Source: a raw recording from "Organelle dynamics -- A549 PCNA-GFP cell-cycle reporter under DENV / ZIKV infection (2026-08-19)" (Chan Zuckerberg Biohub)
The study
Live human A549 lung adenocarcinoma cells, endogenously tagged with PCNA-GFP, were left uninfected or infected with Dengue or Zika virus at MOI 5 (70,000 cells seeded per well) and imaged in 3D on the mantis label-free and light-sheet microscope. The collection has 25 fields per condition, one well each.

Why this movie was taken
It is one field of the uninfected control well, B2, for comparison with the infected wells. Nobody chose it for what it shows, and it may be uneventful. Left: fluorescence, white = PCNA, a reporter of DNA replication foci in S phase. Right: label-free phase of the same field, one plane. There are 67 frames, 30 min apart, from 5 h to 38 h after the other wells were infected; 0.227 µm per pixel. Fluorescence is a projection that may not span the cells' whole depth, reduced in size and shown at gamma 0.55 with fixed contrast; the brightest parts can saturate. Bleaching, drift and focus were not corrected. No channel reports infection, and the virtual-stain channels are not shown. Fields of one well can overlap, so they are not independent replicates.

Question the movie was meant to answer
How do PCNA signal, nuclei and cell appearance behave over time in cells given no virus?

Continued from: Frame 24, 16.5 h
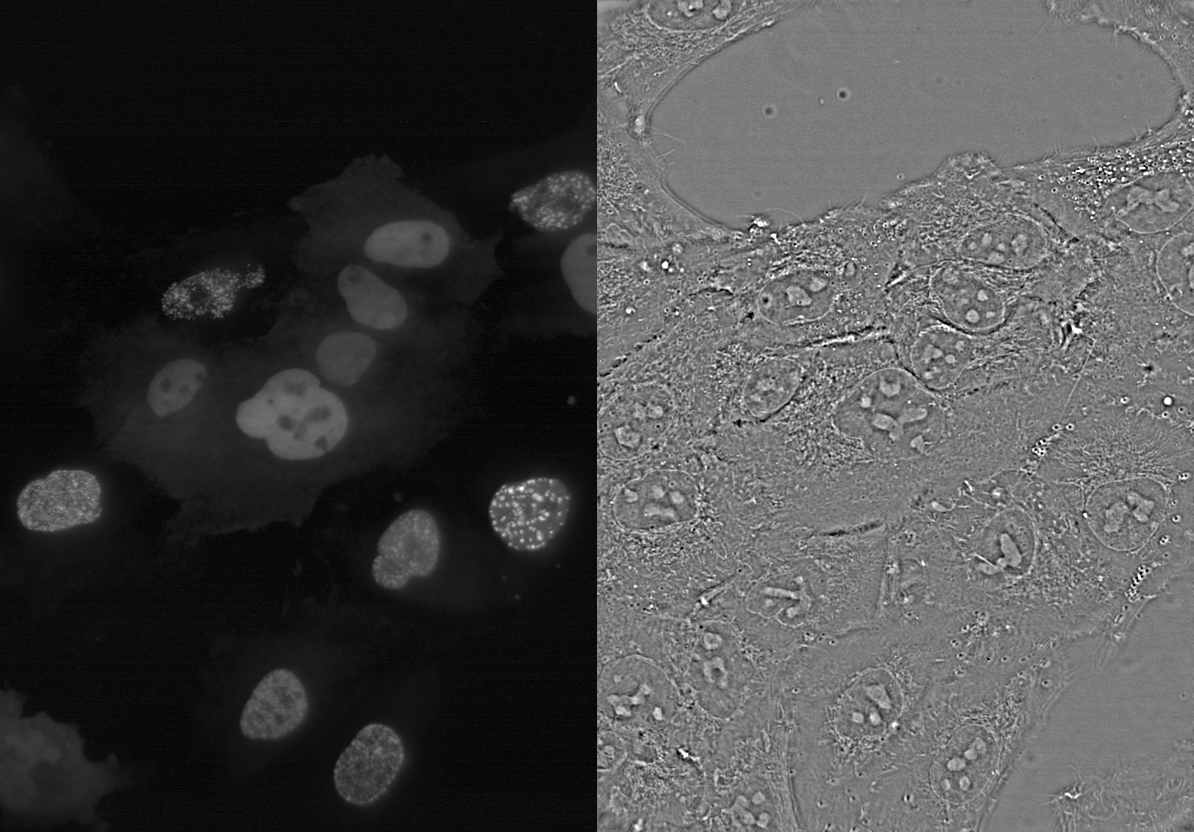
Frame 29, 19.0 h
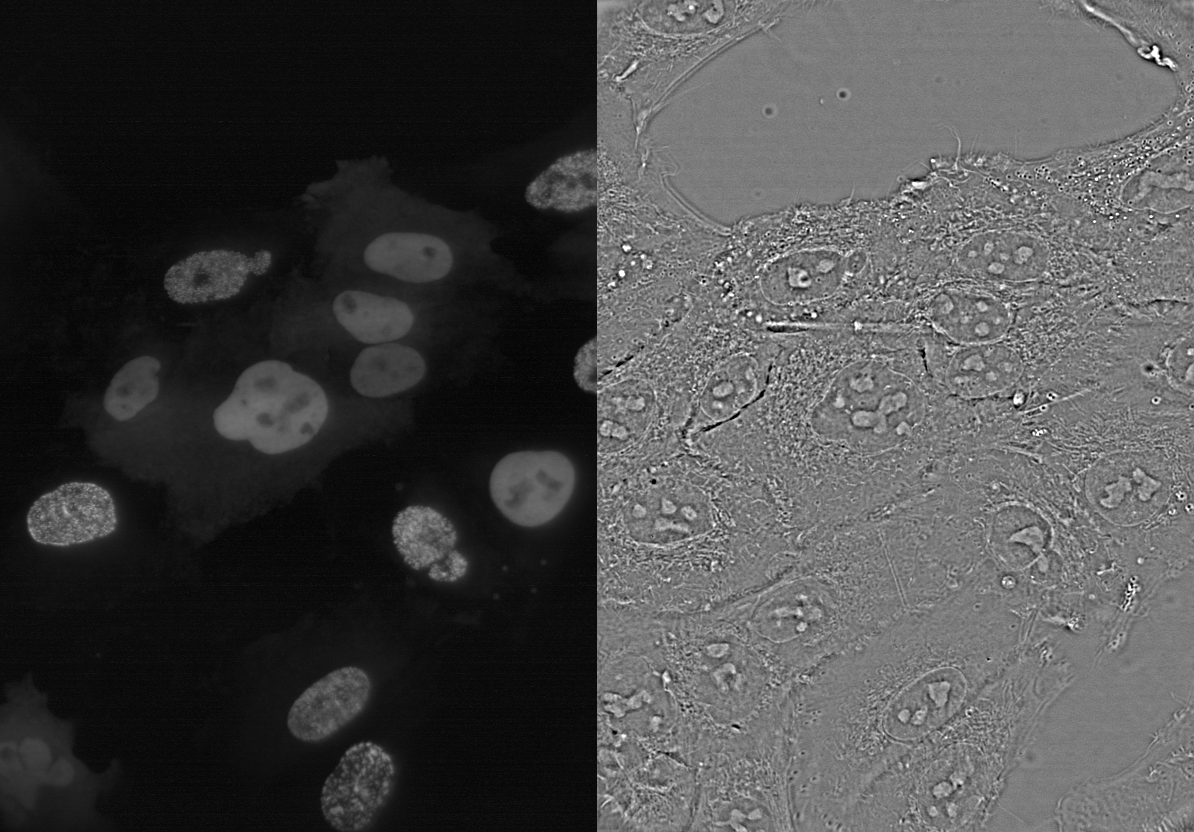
The cell near the right edge has finished replicating. PCNA left nearly all its large foci between 16.5 and 17.0 h, and the last peripheral dots had gone by 17.5 h, leaving an even, G2-like nucleus. The earlier late-S cell ended as abruptly, so the final heterochromatin domains probably complete nearly together.

In the lower-central cell, PCNA foci went from fine to coarse clusters within 30 min. A fine stage that short supports the idea that cells seemingly starting coarse may have passed through it between frames. Its side lobe swung from one side to the other over two hours while the main body reoriented, suggesting nuclear rotation; in other cells, dynein on microtubules drives this.

The upper-left nucleus again went from coarse to finer foci. The lowest nucleus now has clumpier foci, suggesting mid-to-late S after about 12 h of replication. The central lobed nucleus remains focus-free, consistent with a G1 of at least 11 h.

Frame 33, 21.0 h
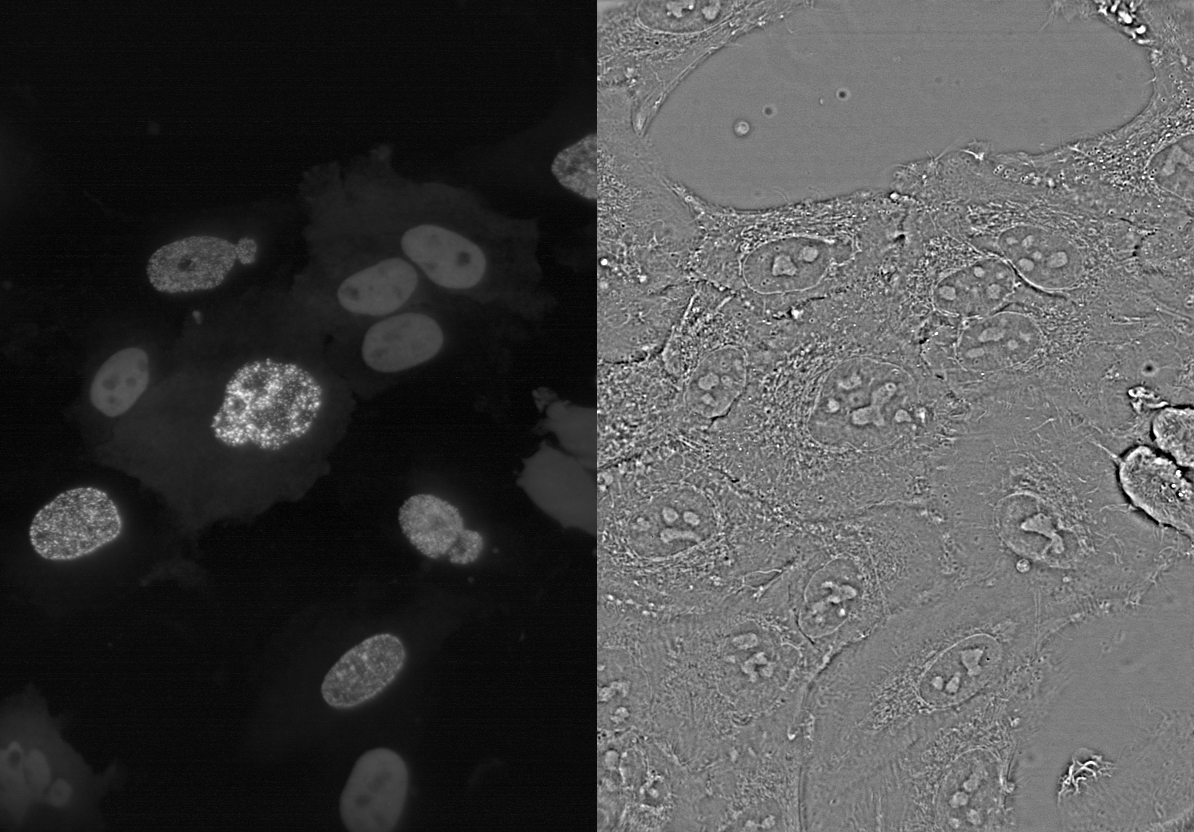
The giant cell's central daughter has ended its long G1 and begun S phase. Its PCNA was even until 20.0 h, formed sparse, faint foci at 20.5 h, then bright, crowded clusters at 21.0 h as the background between them darkened. PCNA is probably moving from the soluble pool onto newly fired origins. G1 lasted about 13.5 h after division. Catching the faint stage strengthens the idea that cells seeming to start coarse passed through it between frames.

The G2-like cell near the right edge has divided. Its nucleus compacted and its nucleoli blurred by 20.0 h, suggesting prophase; by 20.5 h the cell was round with PCNA throughout, and by 21.0 h two daughters lay side by side. Its G2 lasted about 3 h.

The lowest nucleus thinned to separate bright foci, then lost them between 20.0 and 20.5 h, completing an S phase of roughly 13.5 h. The elongated nucleus above it now has a brighter PCNA rim, suggesting mid S.

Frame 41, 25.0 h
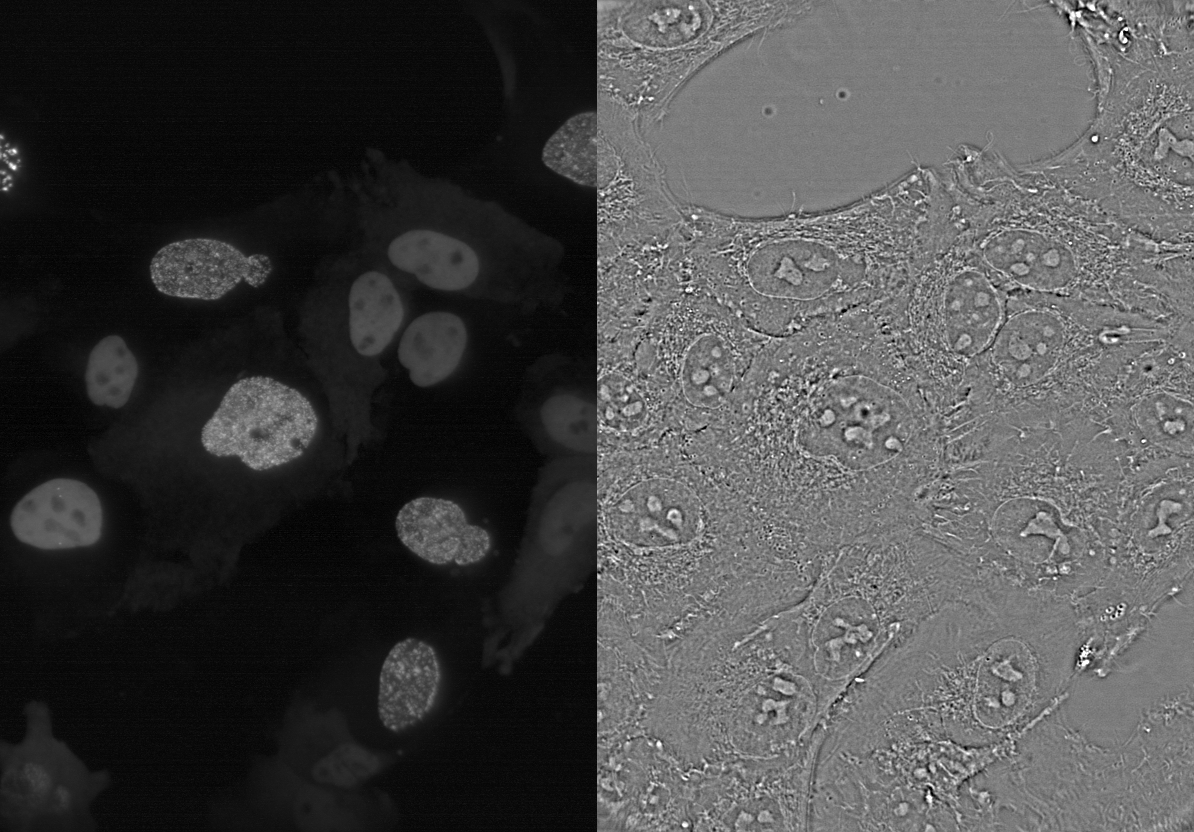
The left-edge cell has completed S phase. PCNA gathered into fewer, larger foci through 23.5 h, dwindled to a few dots in a diffuse pool by 24.5 h, and was even at 25.0 h. Foci first appeared by 9.5 h, so S lasted roughly 15 h, close to the lowest cell's 13.5 h.

That lowest cell has divided, confirming G2 after its foci vanished. It was round by 22.5 h, with PCNA spread dimly through it, and split by 23.5 h; at 25.0 h a dim nucleus is re-forming there. Its G2 lasted about 2 h.

The lower-left corner cell came out of its mitosis with several nuclear bodies in one cytoplasm, suggesting faulty segregation or cytokinesis. Between 23.0 and 23.5 h these bodies abruptly lost PCNA contrast while the flat cytoplasm brightened, without rounding. That fits interphase envelope rupture. By 25.0 h PCNA is returning to them, already with a hint of foci.

In the central lobed nucleus, PCNA clusters have given way to fine, dense foci, the same coarse-to-fine early progression, probably as origins fire across more chromatin. The elongated nucleus still replicates after 13 h.

The right-edge daughters rebuilt nuclei. A left-edge cell without detectable PCNA rounded briefly at 21.5 h, probably in mitosis.

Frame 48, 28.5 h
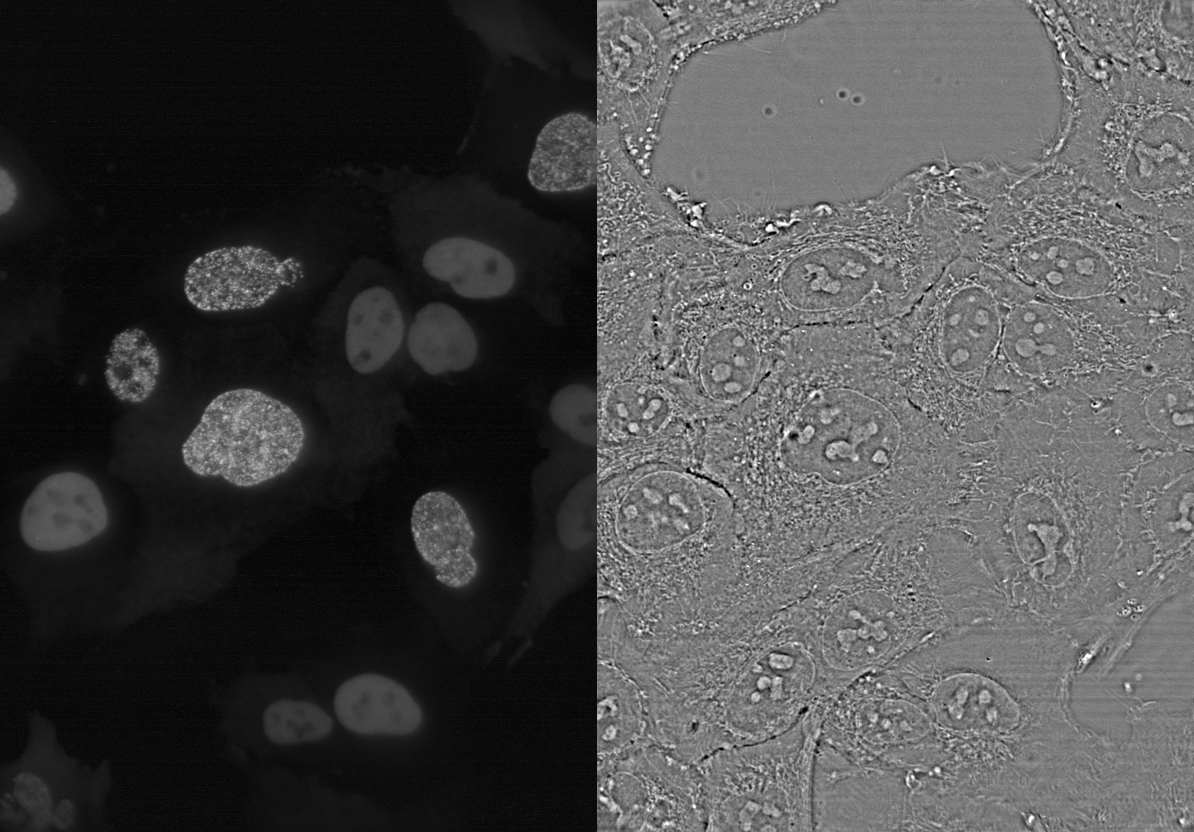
Several cells crossed S-phase boundaries. In the elongated nucleus low in the field, PCNA condensed into fewer, brighter foci by 27.0 h, then became even between 27.5 and 28.0 h. With foci first seen by 12.0 h, its S phase lasted roughly 16 h, and it now looks G2-like beside the dim nucleus. A nucleus cut by the upper left edge lost its large late foci between 25.5 and 26.0 h. The corner cell's nuclear bodies, refilled since their apparent rupture, now carry clear foci, so that cell too has entered S.

The small nucleus left of the central cell, one daughter of the 13.5 h division, showed faint foci at 26.5 h and coarse clusters by 27.0 h, giving a G1 of about 13 h. Its sister, the right-hand nucleus of a close pair, is still even after 15 h, so two cells born together can start S at different times.

The nucleus with a small side bud near the gap has sharper, more separate foci after 12.5 h of replication, suggesting it is past mid S. The central nucleus is still densely replicating after about 8 h. The left-edge nucleus has stayed even for 3.5 h without dividing, nearly as long as the corner cell's G2.

A cell without detectable PCNA rounded beside the gap at 27.0 h, then blebbed and respread; it probably divided.

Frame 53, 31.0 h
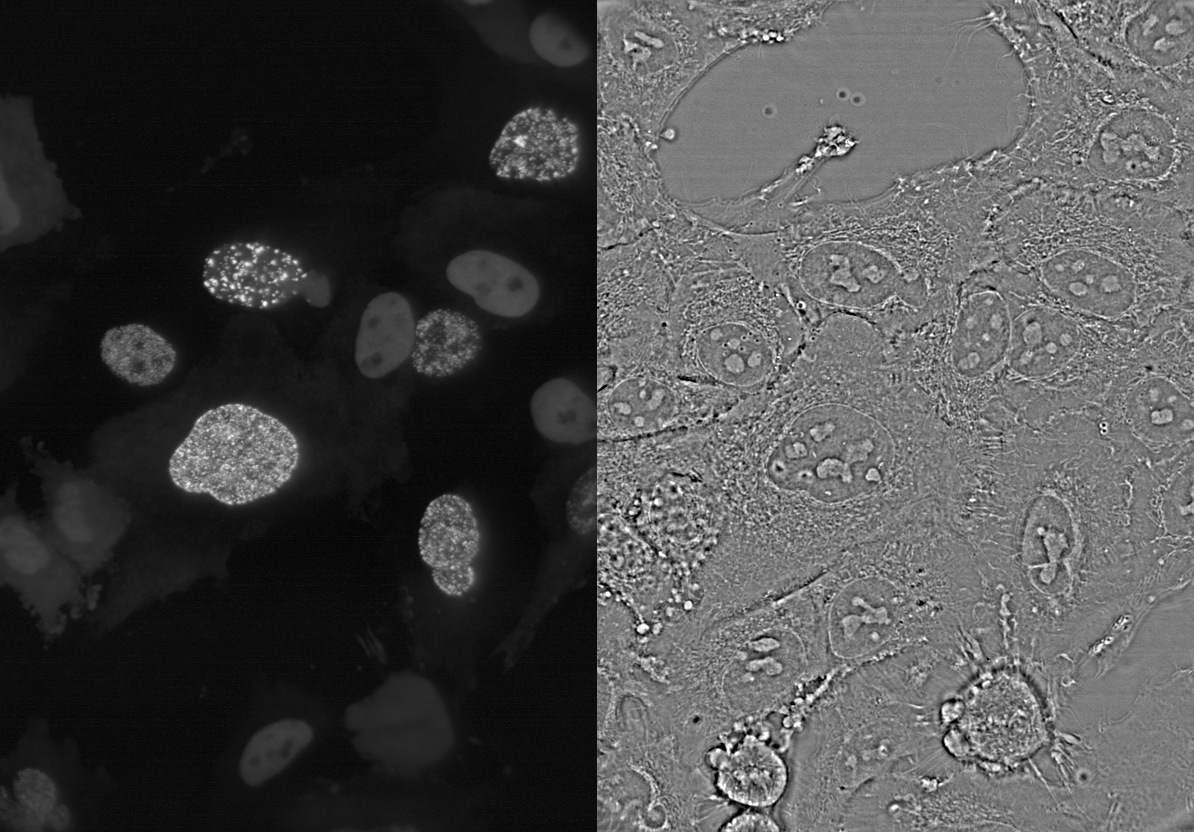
Several cells reach mitosis in this interval. The cell at the upper left edge, without foci since 26.0 h, filled with PCNA at 29.0 h, blebbed, and showed a re-forming nucleus by 30.0 h; its G2 lasted about 3 h. The left-edge cell below it also divided, confirming G2 despite its long wait: its nucleoli blurred at 29.5 h, it was round with PCNA throughout at 30.0 h and split by 30.5 h, and its blebbing daughters are respreading. Its G2 lasted about 5 h, so G2 is variable here. The elongated low nucleus turned granular at 30.0 h, then its cell rounded onto retraction fibres and released PCNA, about 2.5 h after S ended. A nearby cell without detectable PCNA contracted and now forms two apposed round bodies, probably daughters.

The right-hand nucleus of the close pair entered S, with faint foci at 30.0 h becoming clusters by 30.5 h. Born at 13.5 h, it spent about 16.5 h in G1, 3.5 h longer than its sister. Its neighbour has shown no foci since 5.0 h. At the right edge, the lower daughter of the 21.0 h division formed foci at 30.5 h, after about 9.5 h of G1.

The budded nucleus reached late S, with fewer, brightening foci. Its bud, which carried foci earlier, now ends in a smooth lobe, perhaps because that DNA has finished replicating. The central nucleus still replicates after about 10.5 h.

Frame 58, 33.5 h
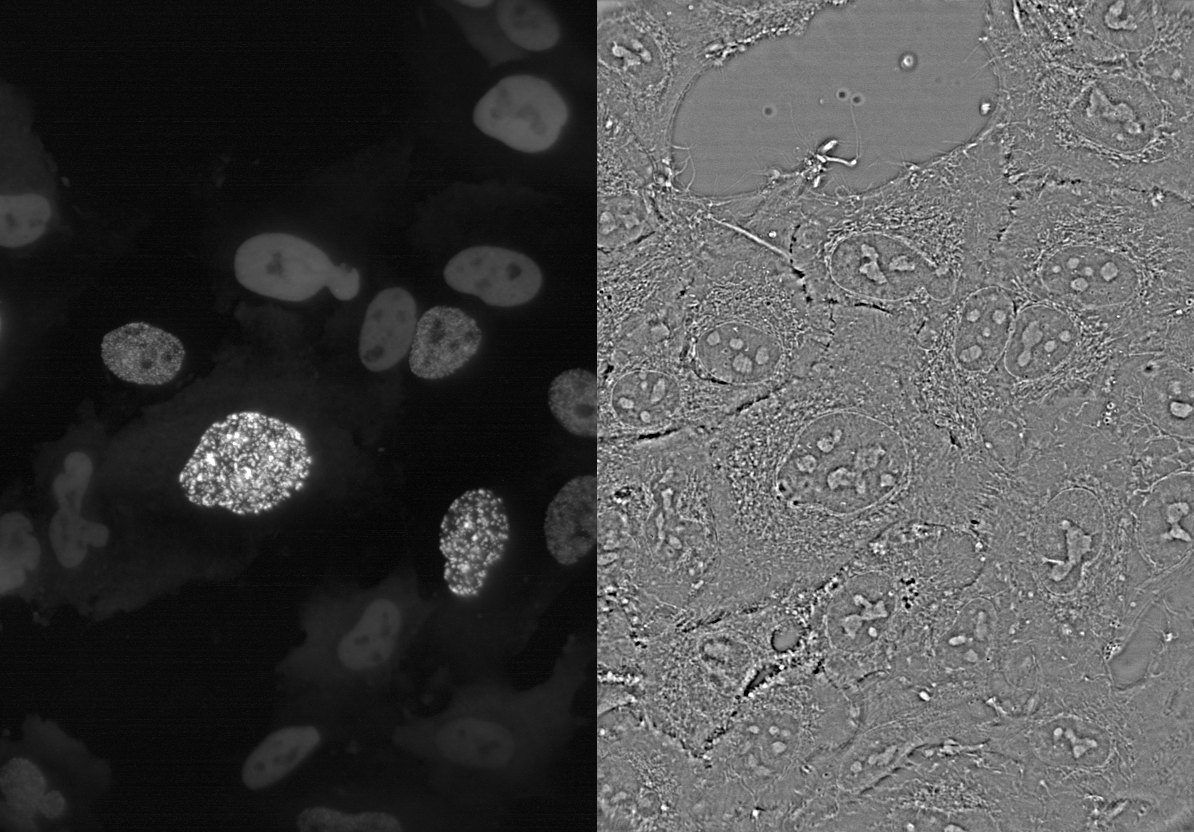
Two cells finish S phase in this interval. The budded nucleus lost nearly all its bright foci between 31.0 and 31.5 h, about 15.5 h after they appeared. The upper-right nucleus kept only scattered dots at 32.5 h and was even by 33.0 h, so its S phase took about 16.5 h. Both are now G2-like. As the first nucleus unloaded its clamps, its dim bud brightened to match the main body, suggesting that soluble PCNA moves between them and that the bud had been dim because PCNA was held at foci elsewhere.

The upper right-edge daughter of the 21.0 h division entered S by 31.5 h, one hour after its sister, with a G1 of about 10.5 h. The newly replicating member of the close pair went from clusters to finer foci, the recurring early pattern. The central nucleus, after about 13 h, now has coarser, brighter clusters and is approaching late S, as is the lobed nucleus to its lower right.

The rounded low cell split by 31.5 h, confirming mitosis; its blebbing daughters flattened and were re-forming nuclei by 32.0 h. At far left, one daughter of the 30.5 h division has rebuilt an elongated nucleus with a side knob, a shape that appeared as the envelope re-formed.

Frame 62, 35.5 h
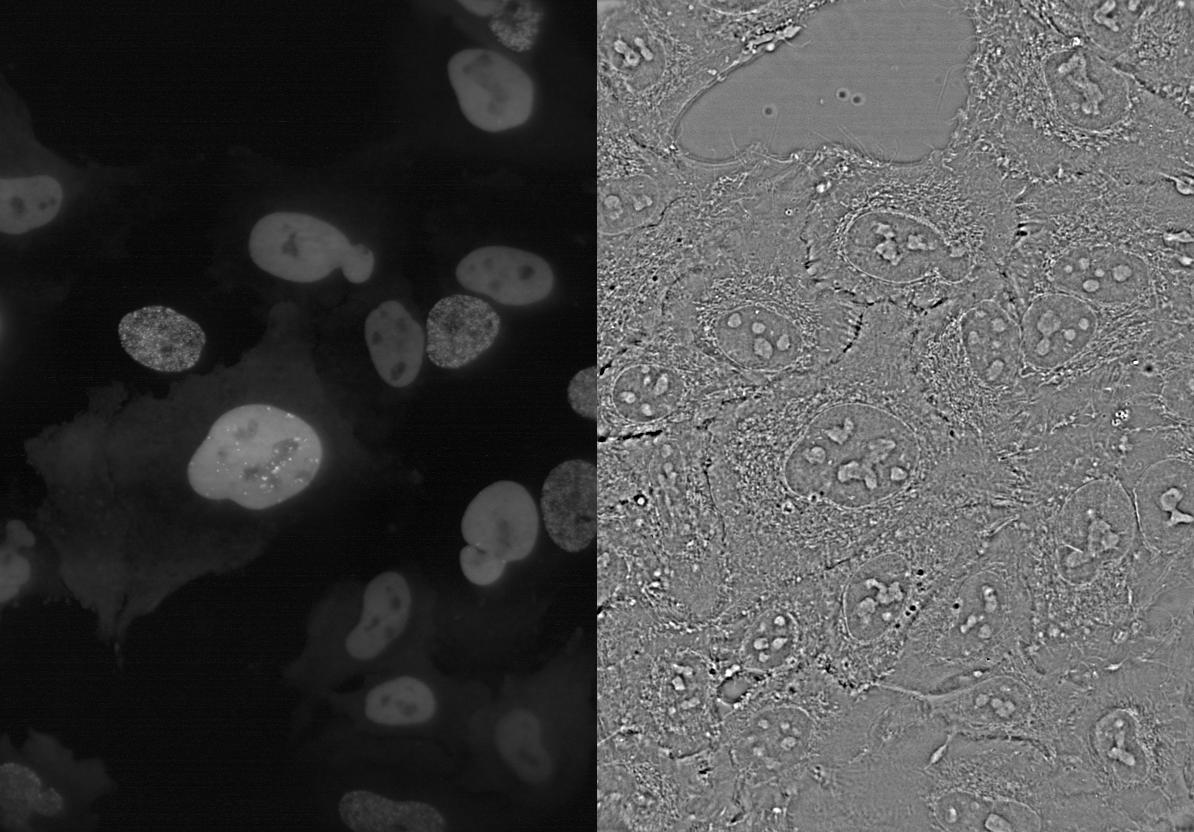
The giant cell's central daughter is nearing the end of S phase. PCNA gathered into separate, larger clusters by 34.5 h, and the nucleoplasm between them brightened at 35.0 h. By 35.5 h only small dots remained, many beside nucleoli, in a strong diffuse pool, as expected when completed heterochromatin domains release their clamps. It has been replicating for 15 h, no longer than smaller nuclei take. If it is polyploid, the extra genome copies probably replicate in parallel. The lobed nucleus to its lower right got there first, losing its foci in both lobes between 34.5 and 35.0 h. It began at 16.5 h, so its S phase took about 18.5 h, the longest followed here.

The elongated, knobbed nucleus at far left lost its PCNA outline between 35.0 and 35.5 h, while the flat cytoplasm there became nearly twice as bright. It was born only 5 h ago and has shown no S phase, its nucleoli persist and the cell has not rounded, so interphase rupture is far likelier than mitosis. In other cells, sharply curved envelope tends to lose lamin B and rupture (PMC8928808), which would suit this misshapen nucleus.

At the top right, another nucleus formed foci by 34.5 h, entering S. At the lower left, a cell without detectable PCNA rounded with a plate-like structure at 34.0 h, then divided; two small nuclei with nucleoli had re-formed by 35.5 h.

